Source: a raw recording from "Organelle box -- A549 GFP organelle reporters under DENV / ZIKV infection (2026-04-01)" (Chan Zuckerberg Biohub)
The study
Live A549 human lung adenocarcinoma cells, each well carrying one GFP-tagged organelle marker (SEC61B, TOMM20, EEA1 or CLTA), were imaged in 3D on a spinning-disk confocal, uninfected or after Dengue or Zika virus was added.

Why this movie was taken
It is one field of an uninfected control (well A1), one of 18 uninfected fields (wells A1, A2) with this marker, for comparison with Dengue and Zika wells. It was not chosen for what it shows and may be uneventful. Left: GFP-SEC61B, an endoplasmic reticulum marker, as the archive's maximum projection, which may not span the cells' whole depth. Right: label-free phase, one plane, reconstructed from brightfield. There are 4 frames, at 0, 6, 12 and 18 h after the first frame; 0.352 µm per pixel. Contrast is fixed, gamma 0.7; the brightest parts can saturate. Bleaching, drift and focus were not corrected. Cells can move, divide or detach unseen between frames. Fields of one well may overlap and are not independent replicates. Predicted nucleus and membrane channels are not shown.

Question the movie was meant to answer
Without virus, how do the ER reporter's distribution and brightness, and the cells' number, shape and arrangement, compare across 18 h?

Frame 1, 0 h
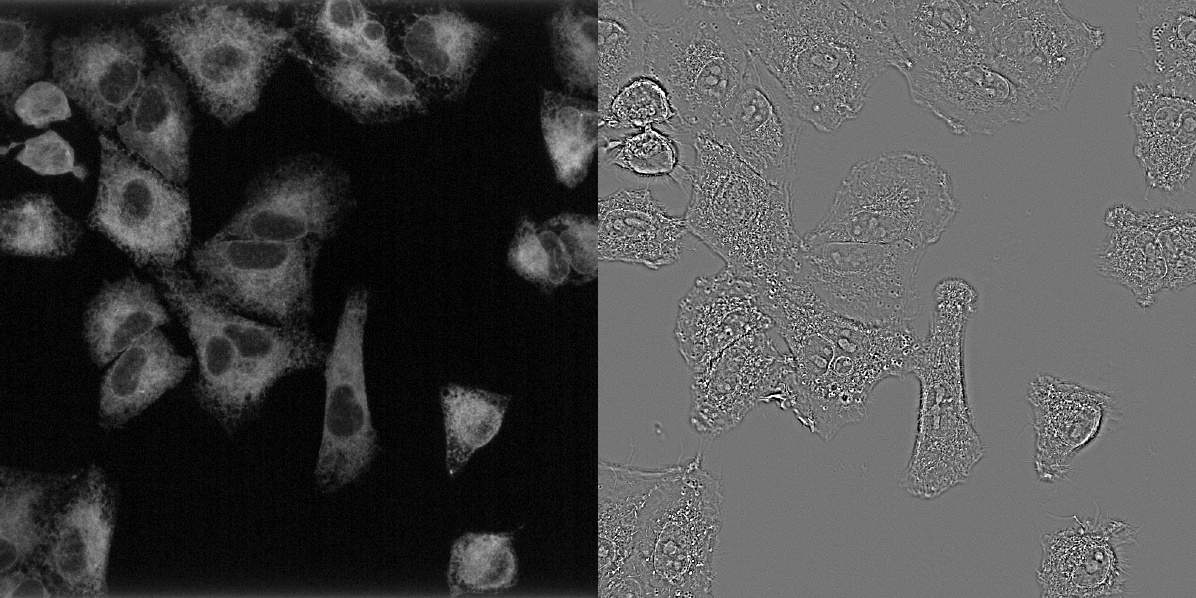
These A549 lung carcinoma cells carry GFP on SEC61B, a tail-anchored subunit of the Sec61 translocon, through which new secretory and membrane proteins enter the endoplasmic reticulum. The reporter therefore maps one continuous membrane system: nuclear envelope, dense perinuclear ER and the finer peripheral network, which microtubules and membrane-shaping proteins keep extended and remodelling. Dengue and Zika viruses are known to replicate on ER membranes and rearrange them; this uninfected well tests how much ER and cell behaviour change over 18 h without virus.

At the start the culture is subconfluent, with small epithelial islands, isolated cells and open substrate to spread into. Most cells are flat and adherent, and their ER looks ordinary: SEC61B outlines dark nuclei as a thin rim, is densest around them and thins to a lacy mesh at the margins, without large aggregates. Brightness differs modestly between cells, through expression or thickness, since projection brightens compact cells. One central cell has two large nuclei in shared cytoplasm. In phase a round third body about 5 µm across, with a nucleolus-like inclusion, sits beside them, so the cell is probably multinucleate, with a micronucleus or small extra nucleus. Two compact, adjacent cells have strong phase edges, thin processes and unusually even SEC61B, and a narrow neck joins them in phase. They are probably sisters respreading after division, but poor attachment or stress could look the same.

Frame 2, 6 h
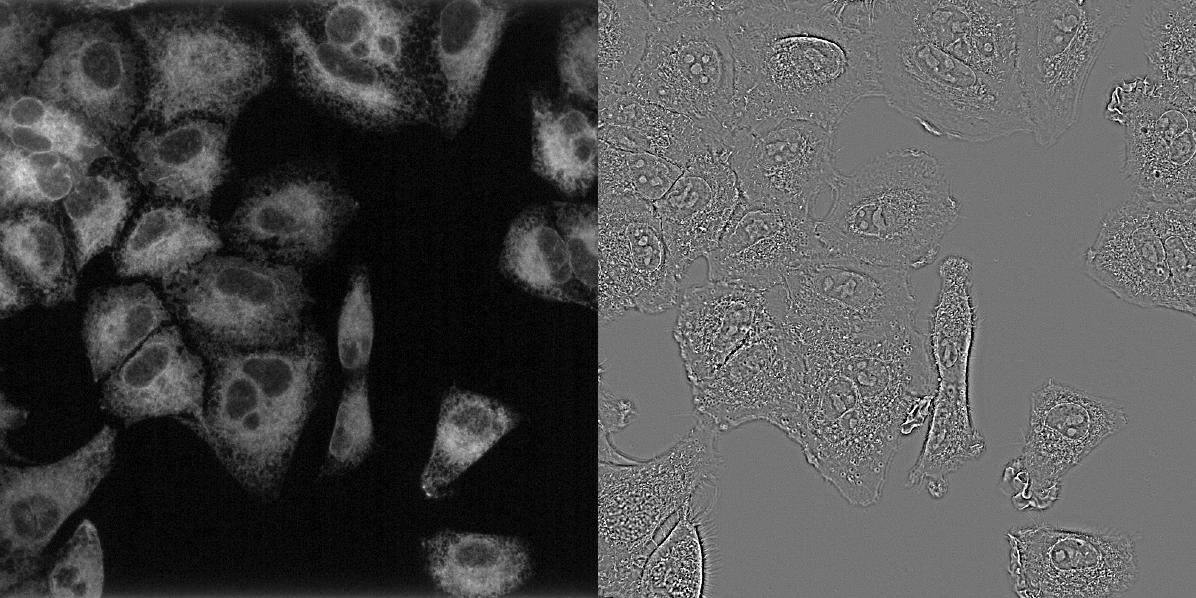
The uninfected cells keep migrating, spreading and tightening their contacts, with no sign of ER collapse. The compact pair is no longer recognizable: flat, bright, ER-rich cells with several nuclear lobes occupy its place in a more crowded left-hand island. That fits respreading after division better than death, but these cells are cut by the field edge, so neighbours could have moved in unseen. Another cell, at lower left, is now compact, with a strong phase edge and a fringe of retraction fibres. Two cells whose nuclei lay flattened against their shared border have moved their nuclei apart, while the pair below remains apposed.

The central cell still holds two large nuclei in one ER field, which strengthens the binucleate reading. The small third body already seen in phase is now clearly rimmed by SEC61B and has shifted to lie below the nuclei, which favours a micronucleus or small nucleus over a vacuole. The isolated elongated cell, which had one nucleus, has become two ER-filled bodies joined at a narrow waist, each with its own SEC61B-rimmed nucleus. They are very probably daughters, although the mitosis fell between frames.

SEC61B keeps its nuclear rims, dense perinuclear ER and lacy margins. The brighter patch at left may reflect thicker, crowded cells rather than ER expansion.

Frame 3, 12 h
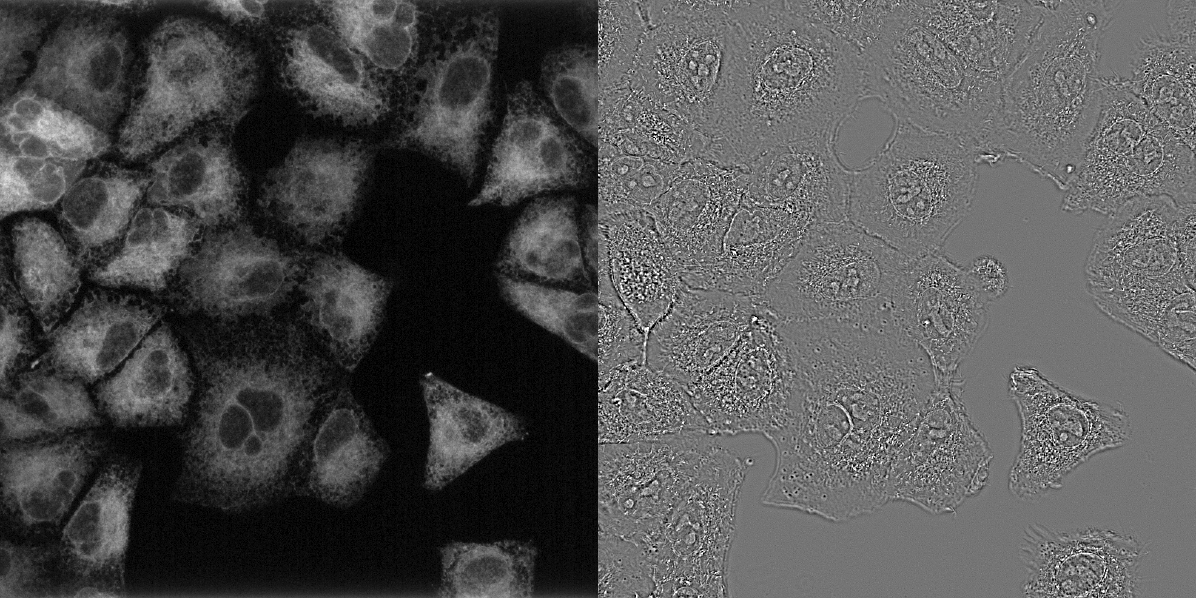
The uninfected cells keep spreading and joining up, and the culture is moving toward confluence, with cells now covering roughly three quarters of the field. Cells fill the gap at the left, and the central island meets the upper one around a small enclosed patch of bare substrate. The waisted elongated cell is gone; two flat cells with one nucleus each flank its former position, adjoin the island and still taper to a narrow contact with each other. That fits daughters spreading apart, though the division itself was not seen.

The central multinucleate cell has broadened markedly, from about 1,600 to 2,900 µm², and its average SEC61B signal has fallen by about a third. The signal summed over the cell did not fall, and cells across the field did not dim on average. Flattening therefore explains the change better than ER loss or bleaching, by thinning the ER under each point of the projection. Its two large nuclei and small third body keep their arrangement, each rimmed by SEC61B, so the abnormality is stable and compatible with active spreading.

Flat cells occupy the place of the compact cell at lower left, so it probably respread. A new oval cell at the left edge has a strong phase edge and ER that hides its nucleus; it may be rounding or simply thick. Elsewhere, nuclear rims and lacy margins persist. The crowded left cluster stays brightest, again consistent with thickness, although expression may differ.

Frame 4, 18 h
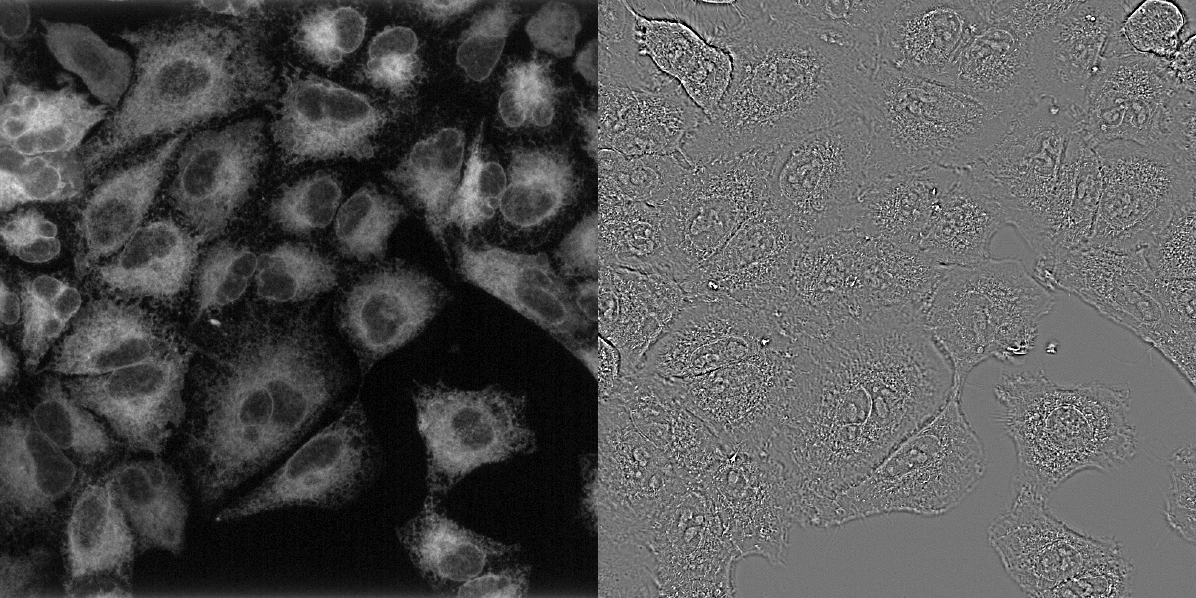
The uninfected cells have closed most of the remaining space, by spreading and probably also by dividing; they now cover nearly nine tenths of the field. The central and right-hand islands meet across the former gap, and the enclosed bare patch is gone. Where single cells lay at the island's centre, two pairs of smaller cells sit with nuclei facing each other and dense ER on their outer sides. They are probably young daughters, though the divisions fell between frames and neighbours could have moved in. At the left edge, two small cells with lobed nuclei lie where one oval cell with hidden nucleus was, perhaps another division.

The central cell keeps two large nuclei, and the small third body is still present beneath them, fainter in SEC61B but with an outline in phase. Its SEC61B signal has not dimmed further, which favours flattening over bleaching at 12 h. The two probable daughters of the elongated cell remain joined by a thin strand.

Three cells at the upper edge are compact, with strong phase edges and unusually even SEC61B. The left one retains a nucleus and has retraction fibres, so stress or retraction is possible. The other two lie side by side and resemble the compact pair at 0 h, so they may be recent sisters, but one is cut by the field edge and their fate is unknown. Elsewhere, nuclear rims, dense perinuclear ER and lacy margins persist. Over 18 h, crowding and cell shape changed far more than ER organization.

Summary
SEC61B marks the ER, one membrane system that wraps the nucleus and spreads outward as sheets and tubules. It changes form with the cell: flat cells show a broad, lacy ER, and compact cells a dense or unusually even one. At 0 h the uninfected A549 cells formed loose islands with open substrate between them. By 6 h a compact pair had been replaced by flat, ER-rich cells, and an elongated cell with one nucleus had become two nucleated bodies joined at a waist. By 12 h two cells, still in narrow contact, flanked that site, islands were merging, and the central multinucleate cell had broadened while its reporter looked dimmer. By 18 h the central and right-hand islands had met, with small paired cells at the centre, and open substrate remained mainly at lower right. Spreading, migration and very probably division filled the field, although no division was caught. Nuclear rims, perinuclear ER and fine margins persisted in most cells, so the ER network was evidently maintained while the cells changed shape.

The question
Partly answered. All four frames show similar ER distribution in most cells: nuclear rim, perinuclear concentration and lacy periphery, without obvious large aggregates. Mean reporter signal within cells rose slightly by 6 h and then stayed steady, so net bleaching was not evident; nothing reached the display ceiling. Brightness varied more between cells than over time. The left cluster was brightest from 6 h. The central cell dimmed as it flattened at 12 h, but its summed signal did not fall. Thickness and expression still prevent reading brightness as ER amount. Visible cells rose from about 26 to 47 by eye, including partial cells, and coverage from under 60% to nearly 90%. A549 cells filmed elsewhere divided about every 21 h [PMC4964947], which predicts a 1.8-fold rise in 18 h; division could therefore account for most of the increase, but immigration cannot be excluded. Most cells stayed flat. Compact cells with strong edges appeared at 0, 6 and 18 h; flat cells later occupied the places of those seen at 0 and 6 h, and similar cells appear in two other uninfected fields, so compaction alone is not a sign of infection. Published Zika-infected cells gather ER into large perinuclear masses [PMC10754076]; none was obvious here. In one Dengue and one Zika field from this study, very bright compact SEC61B patches were commoner by 18 h than in four uninfected fields, but so few fields, at different cell densities, cannot define normal variation or an infection effect.

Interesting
1. The central cell keeps two large nuclei throughout, with a small third body seen in phase from 0 h and rimmed by SEC61B from 6 h; at 18 h its rim is faint. Its nucleolus-like inclusion favours a micronucleus or small nucleus. Other cells also show lobed or clustered nuclei. This could reflect failed cytokinesis or chromosome missegregation. Multinucleation is fairly secure; its origin is not. DNA and lamin staining in 3D, with frequent imaging through mitosis, would test it.

2. In two central pairs at 18 h, nuclei face each other and ER is densest on the outer sides. Sister cells may reposition nuclei and ER after division, and one apposed pair did separate its nuclei between 0 and 6 h. However, an older neighbouring pair had facing nuclei at 0 h, less so at 12 h, and again at 18 h, so facing nuclei need not mark a recent division (low to moderate confidence). Tracking nuclei, centrosomes and ER every few minutes would test it.

3. A narrow connection joins the two cells that very probably came from the elongated cell, at 12 h as a tapered contact and at 18 h as a thin strand. It could be a persistent midbody bridge, a retraction fibre or ordinary contact (low confidence). Tubulin and midbody-marker staining, plus photobleaching across the strand, would distinguish these.

